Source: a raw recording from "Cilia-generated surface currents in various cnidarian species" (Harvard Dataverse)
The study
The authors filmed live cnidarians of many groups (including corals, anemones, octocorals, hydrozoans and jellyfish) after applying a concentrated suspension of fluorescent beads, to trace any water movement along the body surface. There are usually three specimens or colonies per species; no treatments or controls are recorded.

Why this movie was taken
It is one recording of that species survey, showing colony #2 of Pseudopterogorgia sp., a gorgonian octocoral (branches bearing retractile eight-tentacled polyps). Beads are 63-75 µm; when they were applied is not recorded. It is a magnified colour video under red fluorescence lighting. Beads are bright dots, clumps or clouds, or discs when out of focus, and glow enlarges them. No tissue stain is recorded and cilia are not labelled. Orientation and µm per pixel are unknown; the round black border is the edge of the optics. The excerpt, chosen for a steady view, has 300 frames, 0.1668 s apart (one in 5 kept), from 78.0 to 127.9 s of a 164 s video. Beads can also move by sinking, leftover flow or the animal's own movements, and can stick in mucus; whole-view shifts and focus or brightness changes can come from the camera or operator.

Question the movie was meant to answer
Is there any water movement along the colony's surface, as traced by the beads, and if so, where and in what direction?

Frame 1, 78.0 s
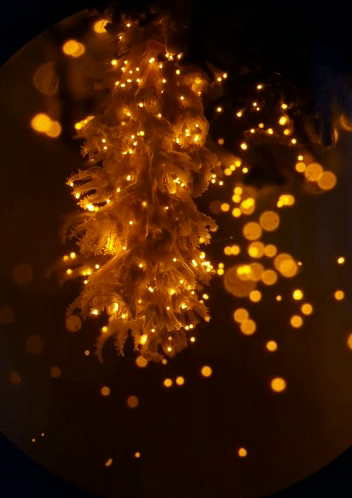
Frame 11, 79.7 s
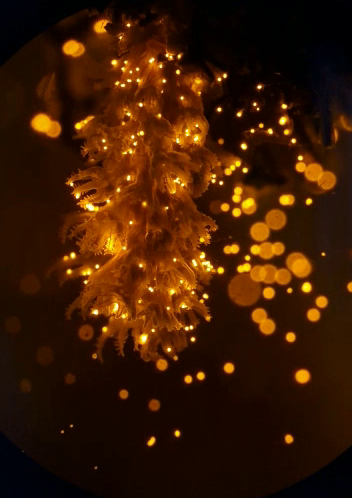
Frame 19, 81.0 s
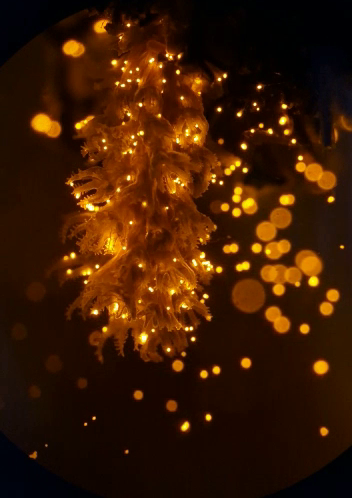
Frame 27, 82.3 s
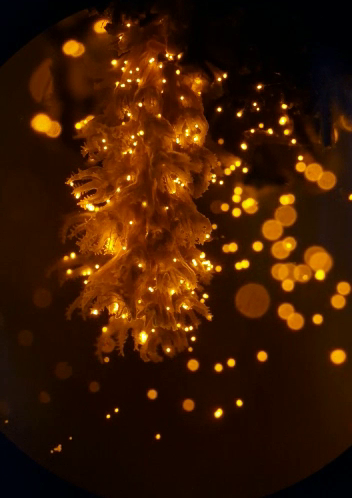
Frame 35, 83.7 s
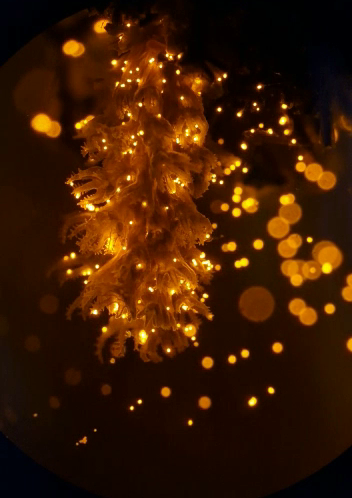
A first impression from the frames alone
Near-tissue beads drift toward the polyps, stop, then go back out almost along their own path. Seen in the contact sheets: the bright bead pair moves toward the branch from 78 s to about 91-95 s, turns, and by 127.9 s lies at least as far out as at the start. The pair baseward of it and the bead at the polyp edge do the same, turning within several seconds of each other. The turn coincides with a halt or slight tipward reversal of a baseward drift. The branch and its attached beads stay in register, so this is not a camera shift. My notes treated the early inward creep as a possible wake eddy or weak ciliary pull and the flow as steady. Inference: a steady ciliary current toward the tissue should not reverse without any visible change in the tissue, so a slowly unsteady lee eddy or sloshing dish water is likelier. A slow change in ciliary beating or in polyp volume is a less likely but more novel alternative.

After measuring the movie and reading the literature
Beads near coral drift in, then back out
A few plastic beads hovering beside a sea-plume branch crept toward its polyps, stopped and moved away again, and most tracked beads further out on the sheltered side slowed and sped up over about the same 10 seconds, so the dish water more likely changed its flow than the coral did.

The question is whether beads beside a sea-plume branch reveal a current made by the colony. No dead or cilia-arrested branch was filmed and only 50 of 164 s are available, so the cause cannot be tested directly.

What is seen: two of two bead pairs outside the polyps on the sheltered side move 8-14 pixels toward the branch, turn at 93-94 s, and move out again. Tissue drift is about a quarter of a pixel. A single bead further out does so weakly. The bead at the polyp edge probably does, but overlaps attached beads for several seconds and is followed there only by eye. The drift along the branch reverses tipward and then resumes.

The return along the same path holds in part. The dimmer pair comes back to within about 4 pixels of its start. The bright pair ends about 15-18 pixels away; the single bead retraces briefly, then carries on to 26 pixels from its start.

The wider water also changes. Of 14 fast bead tracks spanning the turn, 11 slow and then speed up; two of the 14 reverse. At the same image positions, outward speed fell in 16 of 18 cells and was higher again later in 19 of 20. Depth could not be matched. A thin thread at a polyp tip crumples and re-extends as a passive streamer would.

Three results speak against a simple account. Near beads reach their inward peak before the outer beads slow most, the two outermost fast beads hardly change, and no upstream drive was found. The lead is comparable to the smoothing used, and outer beads travel through a varying flow, so I give it little weight. I infer a weakening or shifting eddy behind the branch; leftover flow, convection and handling are all possible sources. A small polyp movement or a weak mucus tether is not excluded.

Colony 1 shows reversals in 23 of 151 moving tracks and colony 3 in 2 of 60, but these are turns of any direction, so they show only that such water can be unsteady.

The nearest paper opened is the source, PMC13111671: it reports no surface currents in the octocorals examined and no extending surface cilia in Pseudopterogorgia, which makes a ciliary reversal very unlikely. Its Methods say filming began after the water settled; in this movie it was still moving. Recirculation behind gorgonian polyps is modelled in PMC10038146.

The observation is partly confirmed, and the unsteady-flow interpretation partly supported, because the flow change is measured but its source is not. What remains is a caution for this movie: slow drift toward polyps here should not be read as a feeding current. Interest is low.

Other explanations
1) Changing ciliary current, about 0.02. For: inward leg near tissue. Against: no surface cilia or currents found in this genus; the flow also changes in cells 10-130 px from the branch. Not tested here by arresting cilia.
2) Polyp volume change, mouth intake or flexion, about 0.07. For: near beads lead; small flank changes. Against: no contraction visible at the turn; outer changes are several px/s while near ones are about 1 px/s. The lead is weak evidence: smoothing spans 21 frames (3.5 s) and the outer beads are moving through a varying flow.
3) Beads held in mucus or on threads, about 0.1. For: thread visible, pairs stay paired, dim pair returns close to its start. Against: bright pair and B end 15-26 px away. A weak tether on the dim pair is not excluded.
4) Camera shift: excluded.
5) Identity swap: excluded for the two pairs by frame-by-frame fits; open for the edge bead.
6) Sinking alone: cannot reverse.

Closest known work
PMC13111671 (opened, passages and Methods) is nearest: same assay and genus, reports no surface current and no surface cilia. Left as new: only that near beads can drift in and back out for tens of seconds in such a recording.
PMC10038146 (opened, passages): simulations and a printed model of gorgonian branches and polyps show slowed, recirculating and reversed flow downstream; unsteadiness is left to future work. Differs: not live, steady and mostly faster flow.
PMC13319206 (opened; octocoral, wake and reversal terms hit only the reference list; abstract: beating epidermal cilia in black corals): different group.
PMC7200650 (abstract only): ciliary vortices on a stony coral under current.
PMC12377810 (abstract only): pulsating corals draw water in; no pulsing seen here.

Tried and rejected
Rigid in-phase slosh of the whole dish: rejected, because near leads outer and the outermost stream is nearly steady. 'Beads merely entering a slow zone': tested at fixed image positions and not enough by itself, although from f15-45 to f120-160 outward vx is lower in 11 of 17 cells, so recovery is incomplete then. Depth return of the dim pair: dropped (steady radius). Lower-left forcing: inconclusive, few tracks at mixed depth. Edge-bead automatic track: failed. First reversal counts in the other movies (27 and 2) replaced by stricter ones; in the main movie strict linking recovers 2 turning tracks, one per pair.
Could the data handling produce it? The image is a 2-D projection, so motion in depth and depth mixing between cells are not seen. Smoothing over 15-31 frames can blur turn times by a few seconds. The excerpt hides what came before and after. None of these creates an 8-14 px turn in the unsmoothed fits of a check.

